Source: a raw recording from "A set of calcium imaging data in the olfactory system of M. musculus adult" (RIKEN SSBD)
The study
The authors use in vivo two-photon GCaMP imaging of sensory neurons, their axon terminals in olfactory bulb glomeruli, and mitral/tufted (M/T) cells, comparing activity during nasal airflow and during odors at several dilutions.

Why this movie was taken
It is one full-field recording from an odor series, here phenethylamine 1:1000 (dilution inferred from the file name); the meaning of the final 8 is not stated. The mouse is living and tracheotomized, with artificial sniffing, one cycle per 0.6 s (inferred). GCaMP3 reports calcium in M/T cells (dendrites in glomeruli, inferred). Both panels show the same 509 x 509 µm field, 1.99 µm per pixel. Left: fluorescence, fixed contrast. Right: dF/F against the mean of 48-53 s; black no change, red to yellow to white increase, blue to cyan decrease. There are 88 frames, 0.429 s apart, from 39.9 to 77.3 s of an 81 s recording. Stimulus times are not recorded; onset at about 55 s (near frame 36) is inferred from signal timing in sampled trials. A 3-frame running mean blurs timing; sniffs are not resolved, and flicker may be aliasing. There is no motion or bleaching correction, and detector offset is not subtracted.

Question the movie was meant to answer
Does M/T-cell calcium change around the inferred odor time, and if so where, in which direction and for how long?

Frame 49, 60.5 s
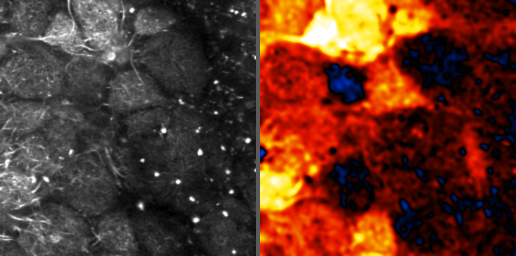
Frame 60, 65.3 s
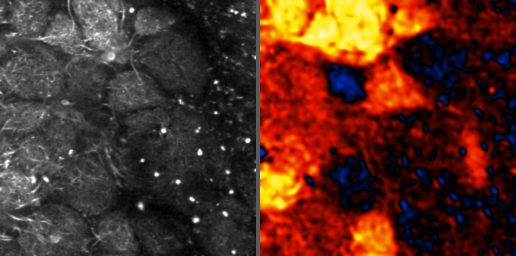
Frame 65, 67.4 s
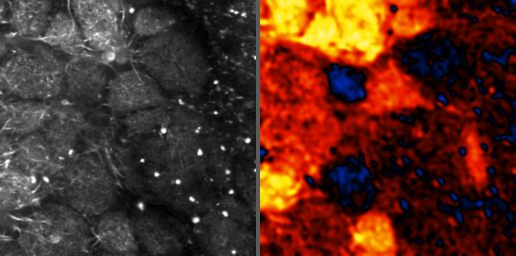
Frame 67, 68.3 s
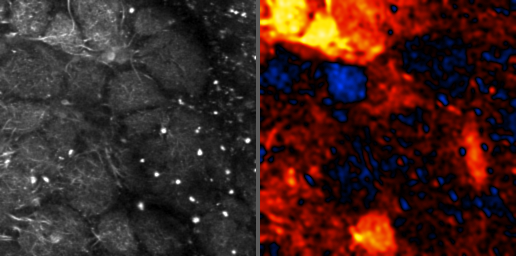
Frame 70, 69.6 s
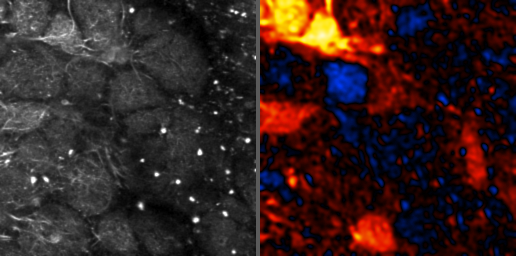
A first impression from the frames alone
One glomerulus reverses from brief elevation to suppression that deepens at the end of the odor response and never recovers. M/T calcium here rises with the field until 56.7 s. It reaches baseline at about 57.5 s, is low from 58.4 s, and deepens to about 15% below reference when neighbouring excitation collapses at 68.3 s. It is still low at 77.3 s. The suppressed area keeps a sharp glomerular outline while flanked first by odor-excited tufts and later by the reactivated left-edge tuft. Suppression that does not track the excitation around it is hard to explain by neighbours feeding inhibition moment by moment. Long-lasting inhibition, a prolonged after-hyperpolarization or lasting loss of airflow-driven input would fit better (inference). M/T suppression nearly always accompanied reduced glutamate input in other work (PMC8059884).

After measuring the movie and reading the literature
One smell relay stays quiet after odor ends
In a mouse smelling phenethylamine, the output-cell signal of one relay station in the smell centre drops within about two seconds and stays low for at least nine seconds past the end of the main odor response in three of three repeats, while most or all of its apparent deepening at odor end is the loss of stray light from bright neighbours.

Which tests are missing comes first: no sensory-terminal or glutamate imaging, airflow-only trial, stimulus record or longer clip exists here, so the cause is untested. What follows concerns one glomerulus in one field, seen in three of three repeats.

Most glomeruli brighten when phenethylamine arrives near 55.5 s. This one rises for about a second, returns to baseline by 57.5 s, lies about 8-13% low late in the odor response, and about 16-23% low after the field collapses at 68 s; it is still low at 77 s. Both other movies agree.

The deepening is mostly not biology. Dark septa around the glomerulus glow during the odor with light from bright neighbours, and at 68 s they lose the same absolute brightness as the glomerulus, without its outline in the step map. Rim subtraction removes the step in three of three movies. Because that depends on how haze is scaled, I added a test that does not: the amplitude of fine dendritic texture inside the glomerulus, which smooth haze cannot alter. Texture falls 32-36% by 57.4-59 s and stays 30-45% low to the end in all three movies. Against my reading, movie 8 keeps a true step of -7.1 +/-2.0%, and gap subtraction leaves -3.1 +/-1.2% in movie 7. The early rise is clear only in movie 8, absent in 7 and weak in 9. 'Never recovers' is made by the clip's end: pre-odor brightness is similar in all three files, and texture may already be recovering slowly in two.

The same texture test shows that the lower and big-right glomeruli are also suppressed during odor, hidden by haze in the raw signal, and return toward baseline afterwards in three of three movies. The bottom-left glomerulus inverts from excited to suppressed. The target alone of these keeps its sign.

The reader's inference from neighbour timing is weakened, since an abutting tuft stays excited to the end and some neighbour correlations are moderate. Saturated lateral inhibition therefore remains possible (30%). I favour lasting loss of tonic sensory drive (45%), by inference. A prolonged after-hyperpolarization is unlikely, because movie 7 shows the suppression almost without prior excitation.

The likely source paper could not be read. The nearest paper opened, PMC13066794, reports bulb after-effects of 10-55 s and stresses sign inversion. What is left as new is a repeated same-sign example beside released and inverted glomeruli: a modest addition to a known kind of response.

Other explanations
1. Sustained lateral or feed-forward inhibition, about 30%. For: an abutting tuft stays excited throughout, so a source never disappears; in movie 8 the texture trace correlates 0.54-0.60 with two neighbours and in movie 9 the gap-corrected trace correlates -0.76 with the left-edge tuft. Against: correlations are within -0.28 to +0.25 in movies 7 and 9 by texture, and suppression is nearly flat while that tuft falls from about +275% to +80%. Excludes a linear drive, not a saturated one.
2. Network after-effect or feedback inhibition, about 12%. For: bulb activity can outlast odor by 10-55 s (PMC13066794). Against: nothing here isolates it.
3. After-hyperpolarization from its own excitation, about 8%. For: movie 8 has a clear brief rise and the deepest suppression. Against: movie 7 has almost no rise yet a similar suppression. The bottom-left glomerulus fits better (+25 to +30% texture early, -17 to -20% late).
4. Axial focus change or bleaching, about 3%. Against: the lower and big-right glomeruli recover toward baseline while the target does not. Axial motion was not measured directly.
5. Display, averaging or excerpting alone, about 2%. The 3-frame mean blurs timing by about 0.4 s and stretches the early rise; the 77.3 s cut creates 'never recovers'; black level changes percentages; unsubtracted haze creates most of the deepening. None produces a persistent, glomerulus-shaped fall in the gray signal and its texture in 3/3 movies.

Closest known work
Nearest opened: PMC13066794 (passages). Same: M/T glomerular calcium in mouse, odor-specific activity lasting 10-15 s after single odors and up to 55 s in repeated blocks. Different: it stresses anticorrelated, inverted OFF responses, whereas this target keeps its sign. Left as new: one repeated example of a same-sign, nearly flat suppression beside glomeruli that are released or inverted.
PMC8059884 (opened, passages): M/T suppression nearly always accompanied by less glutamate; scored to 0.5 s after odor.
PMC11908152 (opened, passages): suppressed and excited M/T glomeruli side by side, stable across trials, modelled by inhibition; warns of mixing with neighbours in epifluorescence. Post-odor persistence not treated in passages read.
PMC13116878 (opened, passages): basal activity depends on airflow and spontaneous sensory firing and could allow decreases.
PMC3610170, PMC7335155 (opened, passages): diffuse M/T signal around glomeruli is analysed in the first; inhibitory sensory responses mentioned in the second. Neither shows this case in passages read.
PMC4219419 (opened, words searched gave no match). PMC6367436: abstract only. PMC3761593 (odor afterimage): not openable, title only.

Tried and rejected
- Noise, lateral drift or repeated frames as the cause: rejected.
- Deepening as a general biological event at odor end: rejected as a 3/3 claim. Rim correction removes it in 3/3; texture keeps a small part in movie 8 only; the gap correction keeps a small part in movie 7 only.
- Dependence on haze scale: at 0.5 of rim or gap haze a step of -3.8 to -5.2% remains in movies 8 and 7; at 1.25-1.5 of the rim it reverses to +2.4 or more (+3.1 to +5.6%) there (movie 9 output was cut off). The texture test needs no scale.
- Reliable early excitation: rejected as a 3/3 claim.
- Unique suppressed glomerulus: rejected.
- Strict independence from neighbours: not established; correlations vary by movie and method.
- Exactly flat plateau: not established. Texture in movie 8 goes from -36 to -45% and movie 9 gap-corrected trace from -19 to -22%.
- Low pre-odor state at 39.9 s as recovery from an earlier event: seen in movie 7 (-9%), not in 8 or 9.

